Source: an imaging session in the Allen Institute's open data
# A motor cortex neuron that at first fired hardest after it had been paid

For seventeen minutes, one neuron in a mouse's motor cortex controlled a water spout. When the cell was active the spout moved towards the mouth, and the mouse won 91 of 107 trials. That looks like mastery. Yet in the opening trials the cell's largest bursts came a second after the water, when they could earn nothing, and the activity it produced at rest would have won about as many trials.

The session is more revealing about the circuit around the cell. Three neighbours tended to switch on a second or more before its useful bursts. Two others fluctuated with it, while most ignored it. For three minutes the local population fell quiet and the rewards nearly stopped, although the microscope shares the blame for those misses. These are observations from one session in one mouse, and the mechanisms offered for them are interpretations.

## The circuit and the task

Layer 2/3 of motor cortex is a recurrent network that combines sensory input with signals about movement and passes the result to the deeper output layers. It is usually hard to say what any one of its cells contributes to behaviour. A brain-computer interface settles this by decree: the experimenter picks a "conditioned neuron" and makes reward depend on it alone.

In published work with this task, mice improved within tens of trials, and the conditioned neuron's response grew about 2.2-fold by trial 40 while most other cells changed little (Daie and colleagues, 2026, bioRxiv preprint, "Functional reorganization of motor cortex connectivity during learning").

Here a seven-month-old, head-fixed female mouse was imaged 58 times a second, about 100 µm deep in primary motor cortex, near the top of layer 2/3. She carried a transgenic calcium sensor targeted to glutamatergic neurons of the VGLUT2 lineage. Her records also list a virus expressing a second sensor in neurons generally, so the cells are probably, but not certainly, excitatory. Her earlier training is not recorded.

Twenty-two hand-picked cells were followed through five minutes of rest and then the task. Each was measured within an outline, which the microscope repositioned about twice a second to track brain movement. Two cells were too sensitive to small image shifts, which leaves the conditioned neuron and 19 "neighbours", meaning cells in the same field of view at unknown distances. Activity is given as ΔF/F, the fractional rise in fluorescence over baseline. A "burst" is a rise above 0.8, and typically lasted about 0.9 s.

Each trial began with the spout withdrawing and a tone sounding. Whenever the conditioned neuron's fluorescence exceeded a threshold, the spout stepped forward, faster for brighter signals. Thirteen steps within ten seconds covered the 6 mm to the mouth, and a lick then released water. The next trial waited until the cell had fallen back below threshold. The experimenter halved the sensitivity at trial 20, lowered the threshold at trial 70 and raised it part of the way back at trial 76.

## The conditioned neuron began as a drinking cell

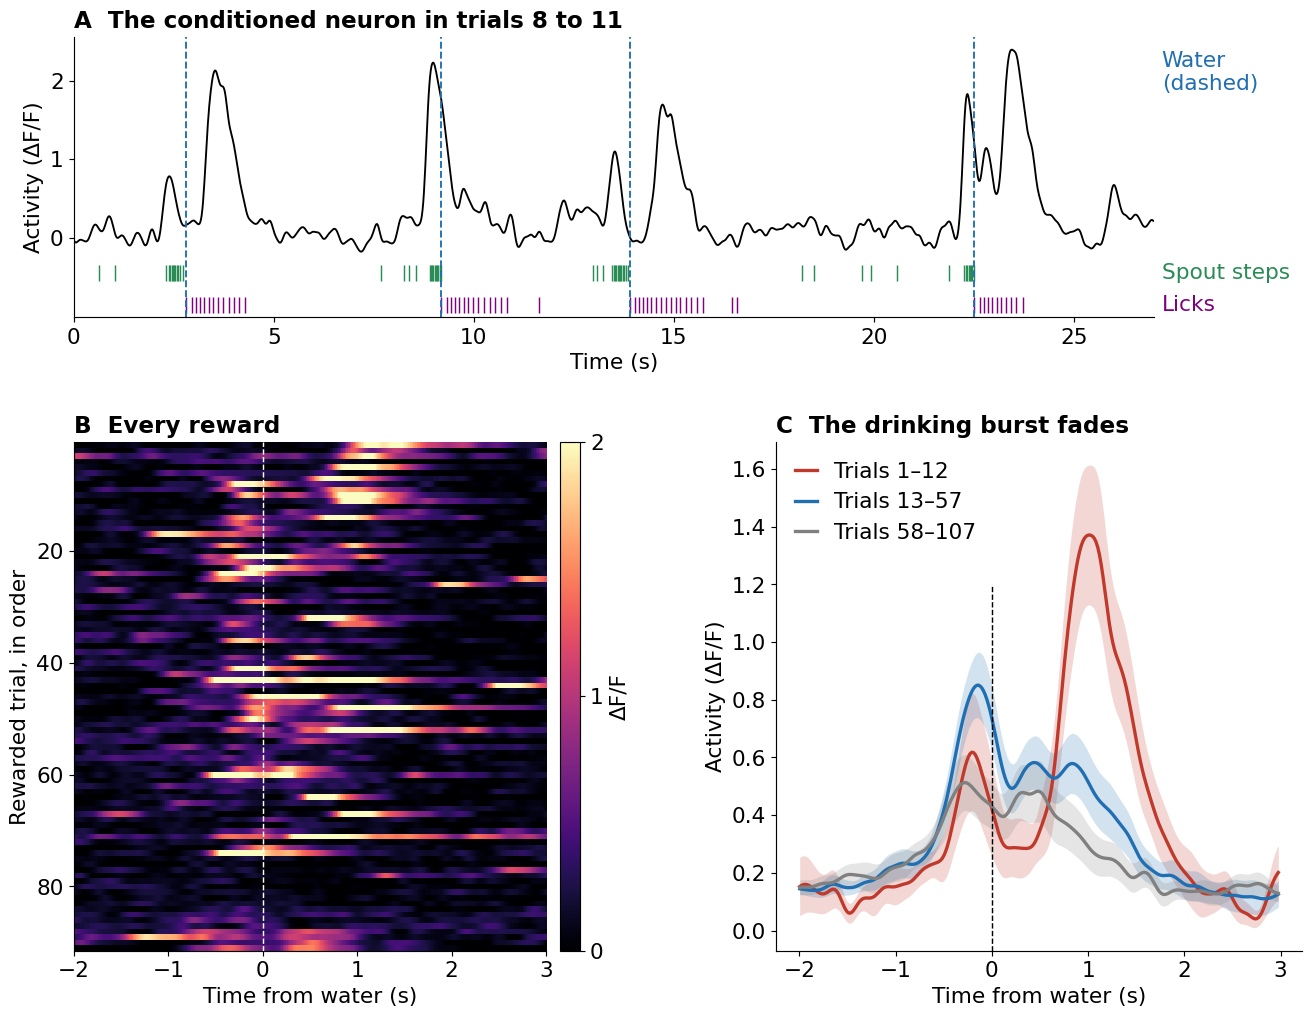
The conditioned neuron had two moments of activity around each reward. One came in the last half second before the water. That peak is guaranteed by the task, since activity is what brings the spout. The other came about a second after the water, in the middle of the licking bout. Nothing in the task called for it, and it only delayed the next trial.

At first the unneeded peak was much the larger. In trials 1 to 12, activity averaged 1.07 ΔF/F between 0.6 and 1.4 s after the water, against 0.45 in the 0.6 s before it. A drinking burst followed 8 of those 11 rewards, but only 21 of the remaining 80. The drinking response fell to 0.49 in trials 13 to 57 and to 0.31 thereafter. These blocks were drawn after seeing the data; the decline over the whole session is modest (rank correlation with trial number −0.24, p = 0.02) and rests mainly on those opening trials.

It is tempting to say that learning moved the burst from after the reward to before it. The evidence does not go that far. Activity before the reward rose to 0.66 in trials 13 to 57, but the harder rule demanded more activity for most of that period. It then returned to 0.45, with no trend overall (p = 0.23).

Nor was the cell simply following the tongue. Its drinking response halved while the number of licks in the same window barely changed, from 6.0 to 5.4, although licking did decline later. The response also persisted on trials free of the tracking errors described below. My guess is that the cell takes part in some action that accompanies eager drinking, such as a forelimb or postural adjustment, and that this action waned. A reward signal that habituates would look the same.

## Resting activity would have won most trials

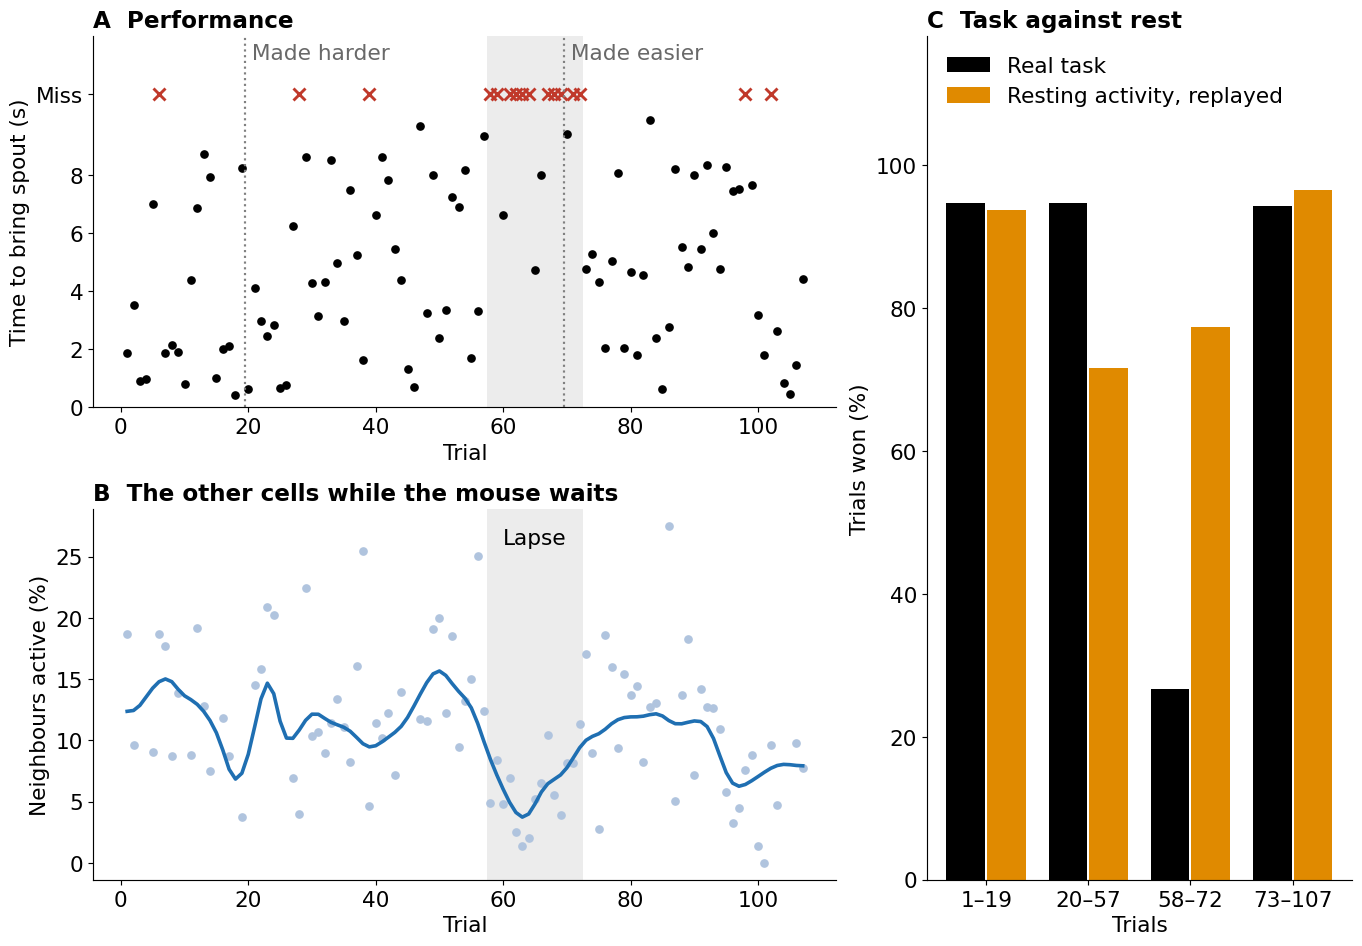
The rule that turned fluorescence into steps can be reconstructed closely enough to reproduce the outcome of 106 of the 107 trials, with a median timing error of 0.1 s. Applied to the conditioned neuron's activity during the earlier rest period, it wins 84% of trials. The mouse won 85%.

The reason is that the threshold sat close to the cell's resting brightness, where small fluctuations and imaging noise repeatedly crossed it. The spout could creep all the way in without any large event. In 49 of the 91 successes the cell produced no burst before the spout arrived, and only 24% of all steps occurred during bursts.

The cell did do better than rest under the harder rule. In trials 20 to 57 it won 95% of trials against an expected 72%. In the first 19 trials it delivered the spout in a median of 2.1 s, against 4.2 s for resting activity, though so few trials could differ that much by chance. It burst 7.0 times a minute in both periods, compared with 3.1 at rest.

So the cell's burst rate roughly doubled in the first half of the task, but the increase was there from the first block and did not grow. After trial 72 the rate was only 4.4 a minute. Engagement and drinking probably account for the early rise. This session does not show the progressive strengthening reported across mice. One possible reason is that a spout which arrives anyway gives the circuit little information about which activity deserves credit.

## Three cells switched on before the useful bursts

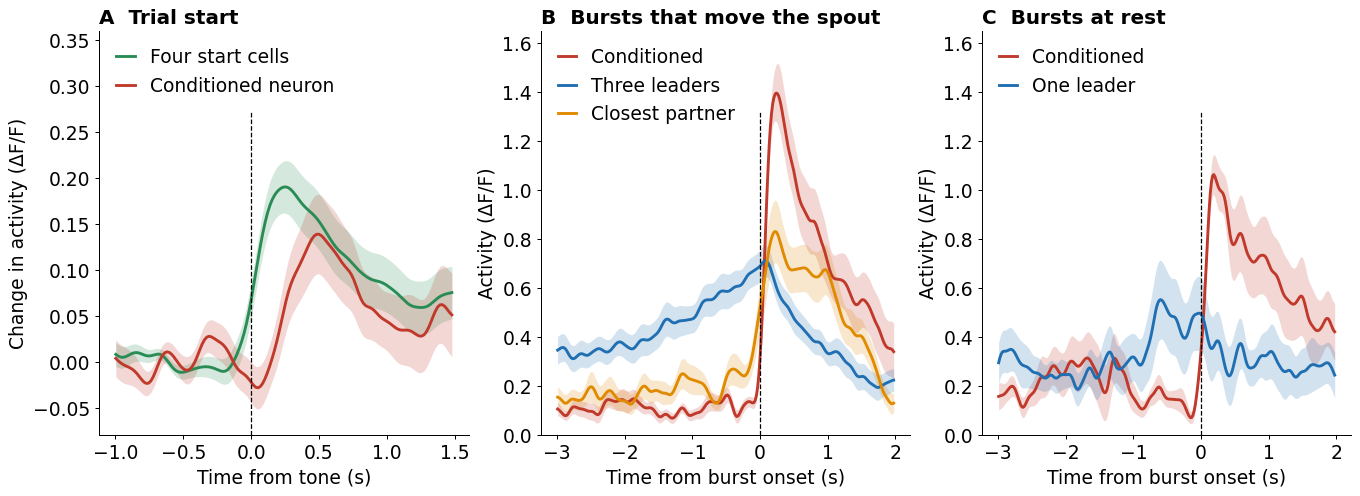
The conditioned neuron's bursts began abruptly, but the circuit gave warning. There were 28 isolated bursts that started while the mouse was waiting, at least a second into the trial, and every one was followed by water within a second. Before them, three neighbours were already active. Between 0.9 and 0.2 s before burst onset these "leaders" averaged 0.58 ΔF/F, against 0.22 at other waiting moments. Their average activity climbed, peaked as the burst began and then fell away (panel B).

The smooth climb is largely a product of averaging. On single occasions a leader typically switched on within a few tenths of a second, at a variable time about one to two seconds ahead of the burst. Usually only one or two of the three took part.

The warning was informative. With leaders chosen from other parts of the session, their activity ranked a moment before a burst above an ordinary waiting moment 85% of the time, where chance is 50%. The same three cells were chosen every time. The conditioned neuron's own preceding activity managed 61%, and measures of brain motion 42 to 56%. A burst was still not assured: it followed strong leader activity within a second about a third of the time, against 4% otherwise.

The leaders were not just tracking elapsed time or the approaching spout. Their score stayed at 85% when the comparison moments were matched for time since the tone, or for spout position and recent steps. One leader also rose ahead of the 15 bursts at rest, by 0.28 ΔF/F (panel C). The other two did not do so reliably.

Sustained activity that ends in a sudden burst resembles the passage from preparing a movement to making it, a familiar pattern in motor cortex. The leaders might excite the conditioned neuron, or both might follow a sequence driven from elsewhere. Timing alone cannot decide. Daie and colleagues concluded that learning this task reroutes preparatory activity towards the cells that control the conditioned neuron. Their preparatory cells were active before the trial began, so the resemblance is loose, but these leaders are plausible material for such a change.

## The start of a trial reached two leaders early

Four of the 20 cells responded promptly to the start of a trial, by 0.12 to 0.17 ΔF/F, together peaking about a quarter of a second after the tone (panel A above). Two of these four "start cells" were also leaders. The conditioned neuron followed later, peaking near half a second. Its average response came mostly from just 14 trials in which it burst within the first second.

The start cells' activity partly foretold the trial: the higher it was, the sooner the spout arrived (rank correlation −0.29, p = 0.003). This held after allowing for the conditioned neuron's own early activity and for trial number, and after setting aside the fastest trials and the lapse described below. The link came from the two leaders, while the other two start cells predicted nothing.

The tone was not the only trigger. One start cell began to rise before the tone, just after the spout withdrew. Start responses were also only about a quarter as large after missed trials, when the spout had less far to withdraw, although most misses fell in a period of generally low activity. The end of a missed trial itself drew no detectable response from any cell, on only 16 occasions.

The likely picture is that the sound and the departing spout push a few cells into a state of readiness, from which a burst in the conditioned neuron becomes more probable but is far from assured.

## A three-minute lapse was shared across the population

Between trials 58 and 72 the mouse won only 4 of 15 trials, far below what resting activity would have achieved. The lapse began with no change in the rule. The conditioned neuron's burst rate fell from 7.0 to 0.7 a minute.

Its neighbours quietened with it. While the mouse waited for the spout, the share of neighbours active at any moment (above 0.6 ΔF/F) fell from 12% to 6%, and recovered to 11% in the following 16 trials. Fourteen of the 19 cells became less active. Because these figures cover waiting time only, they do not simply reflect the missing drinking responses. The mouse had not lost interest in water: on all four occasions when the spout arrived, she licked it within 0.15 s.

Mice are known to switch between engaged and disengaged states lasting minutes, linked to arousal and movement (Hulsey and colleagues, 2024, Cell Reports). A fall in arousal or body movement is the most likely explanation for the quiet, although neither could be checked here. The misses could then deepen it, since no water means less to rouse the animal.

The quiet cortex was not the only cause of those misses. For 80% of the waiting time in the lapse, against 34% before it, the microscope held the conditioned neuron's outline slightly to one side, a shift that instantly dims the cell by 13%. This explains most of its 7% loss of brightness between bursts, which matters so close to threshold. Without the dimming, the same activity would have won roughly 8 to 12 of the 15 trials. The quiet itself was real, however. Bursts would still have numbered fewer than two a minute, and the neighbours were half as active as before with the outlines in either position.

Steady rewards resumed at trial 73, just as the outline moved back. Recovery was also helped by the lowered threshold. Under the old rule, the last 35 trials would have yielded roughly 25 rewards instead of 33.

## A noisy sequence ran through the reward

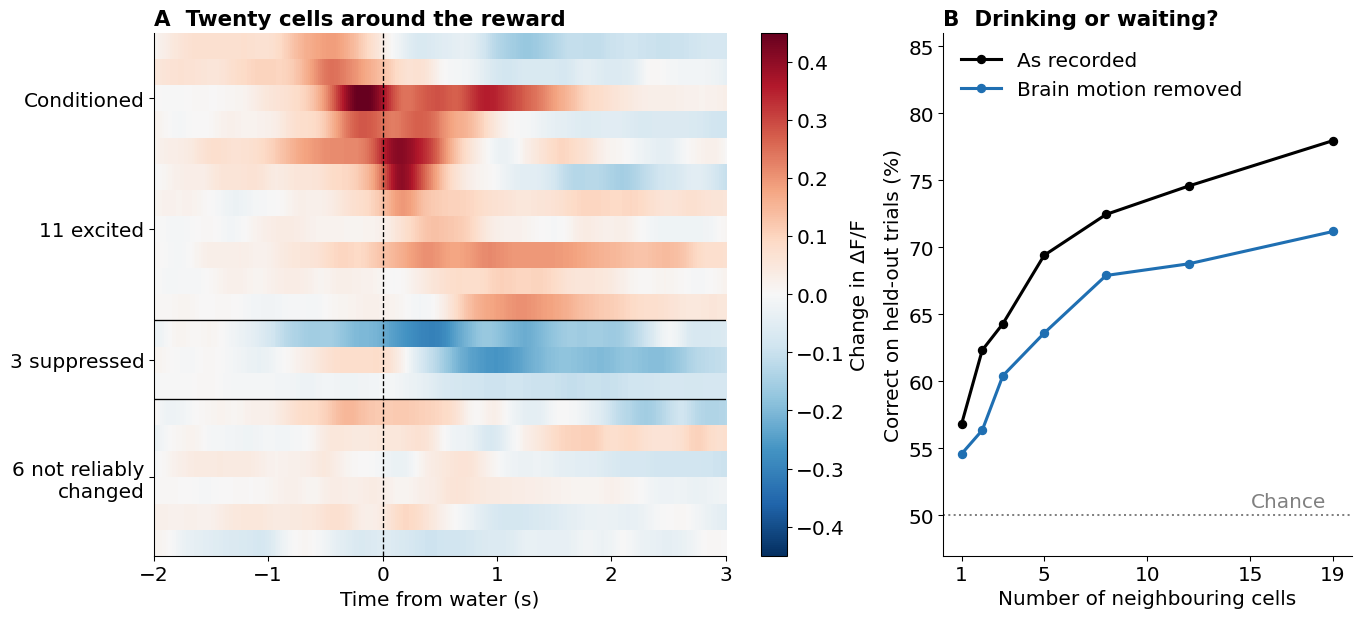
Fourteen of the 20 cells changed their activity around the reward, beyond what shifted timing or measured brain motion could explain. Eleven were mainly excited and three suppressed. Two leaders peaked about 0.45 s before the water. The conditioned neuron and one partner peaked about 0.2 s before it. Three cells peaked about 0.15 s after it, one at 0.4 s, and three more at 0.9 to 1.2 s. The order was broadly repeated in alternate trials (rank correlation 0.70).

Single trials were much less orderly. On held-out trials, an average neighbour distinguished a second of drinking from a second of waiting 57% of the time. Five cells reached 69% and all 19 reached 78%, against a chance level of 50%. With motion-related signals removed, the 19 cells reached 71%. Brain motion alone scored 73%, so it was about as informative as this small population.

The sequence probably reflects successive parts of an action: getting ready, reaching with the tongue, drinking and settling. Water was always triggered by a lick, so taste, reward and movement cannot be separated. Each cell seems to join its part on only some occasions, which would explain why accuracy grows slowly as cells are added.

## The conditioned neuron belonged to a small group

Once average task responses and motion were taken out, the cells were only weakly coupled. The mean correlation between pairs was 0.06 during the task and 0.10 at rest. The strongest shared pattern carried 13% of the variance, about twice the chance level. Pairs that were coupled at rest tended to be coupled in the task (correlation between the two patterns 0.56, compared with 0.76 between the two halves of the task).

The conditioned neuron had two clear partners, with correlations of 0.30 and 0.37, and one of the two cells set aside may be a third. Its correlations with the other 17 neighbours lay between −0.11 and 0.14. One partner, shown in orange in the burst figure, rose almost simultaneously with it, even in bursts far from any reward. Such selectivity argues against a general glow from surrounding tissue as the source, though local contamination remains possible.

These partnerships depended on context. At rest the same two correlations were only 0.17 and 0.11, while a different cell was the closest companion (0.34 at rest, 0.06 in the task). The rest values depend on few bursts and are uncertain. The task partners were already in place in the first 19 trials and did not strengthen. The task therefore probably called on an existing group of cells with shared input, and did not build a new one.

## Tracking errors could also move the spout

From time to time the microscope's estimate of the brain's position jumped sideways, taking the outlines with it, and then returned. These were errors of tracking, not jumps of the tissue. In 149 of 153 cases the cells' brightness switched within one frame of a tracking update, a clock that the brain has no way to follow.

The outlines were displaced for less than 1% of the time in the first 19 trials, but for 28% in trials 89 to 99 and nearly half the time thereafter. Errors were about twice as common within a second of reward as at other times, probably because they helped to bring the spout, and perhaps because small real movements provoked them.

With its outline displaced, the conditioned neuron appeared 19% brighter. Outside bursts, the spout then advanced at 3.5 steps a second instead of 1.4. Other cells dimmed by up to 44%, which accounts for much of the neighbours' apparent decline in the last trials.

The mouse thus had a route to water that needed no extra spikes. In trials 89 to 100 she won 11 of 12 trials without a single burst while waiting. Without the false brightening she would have won about three, so these late successes say little about skill. The most convincing sign of neural organisation in this session is therefore not the success rate but the sequence that ran from the leaders, through the conditioned neuron and its partners, to the cells active during drinking.

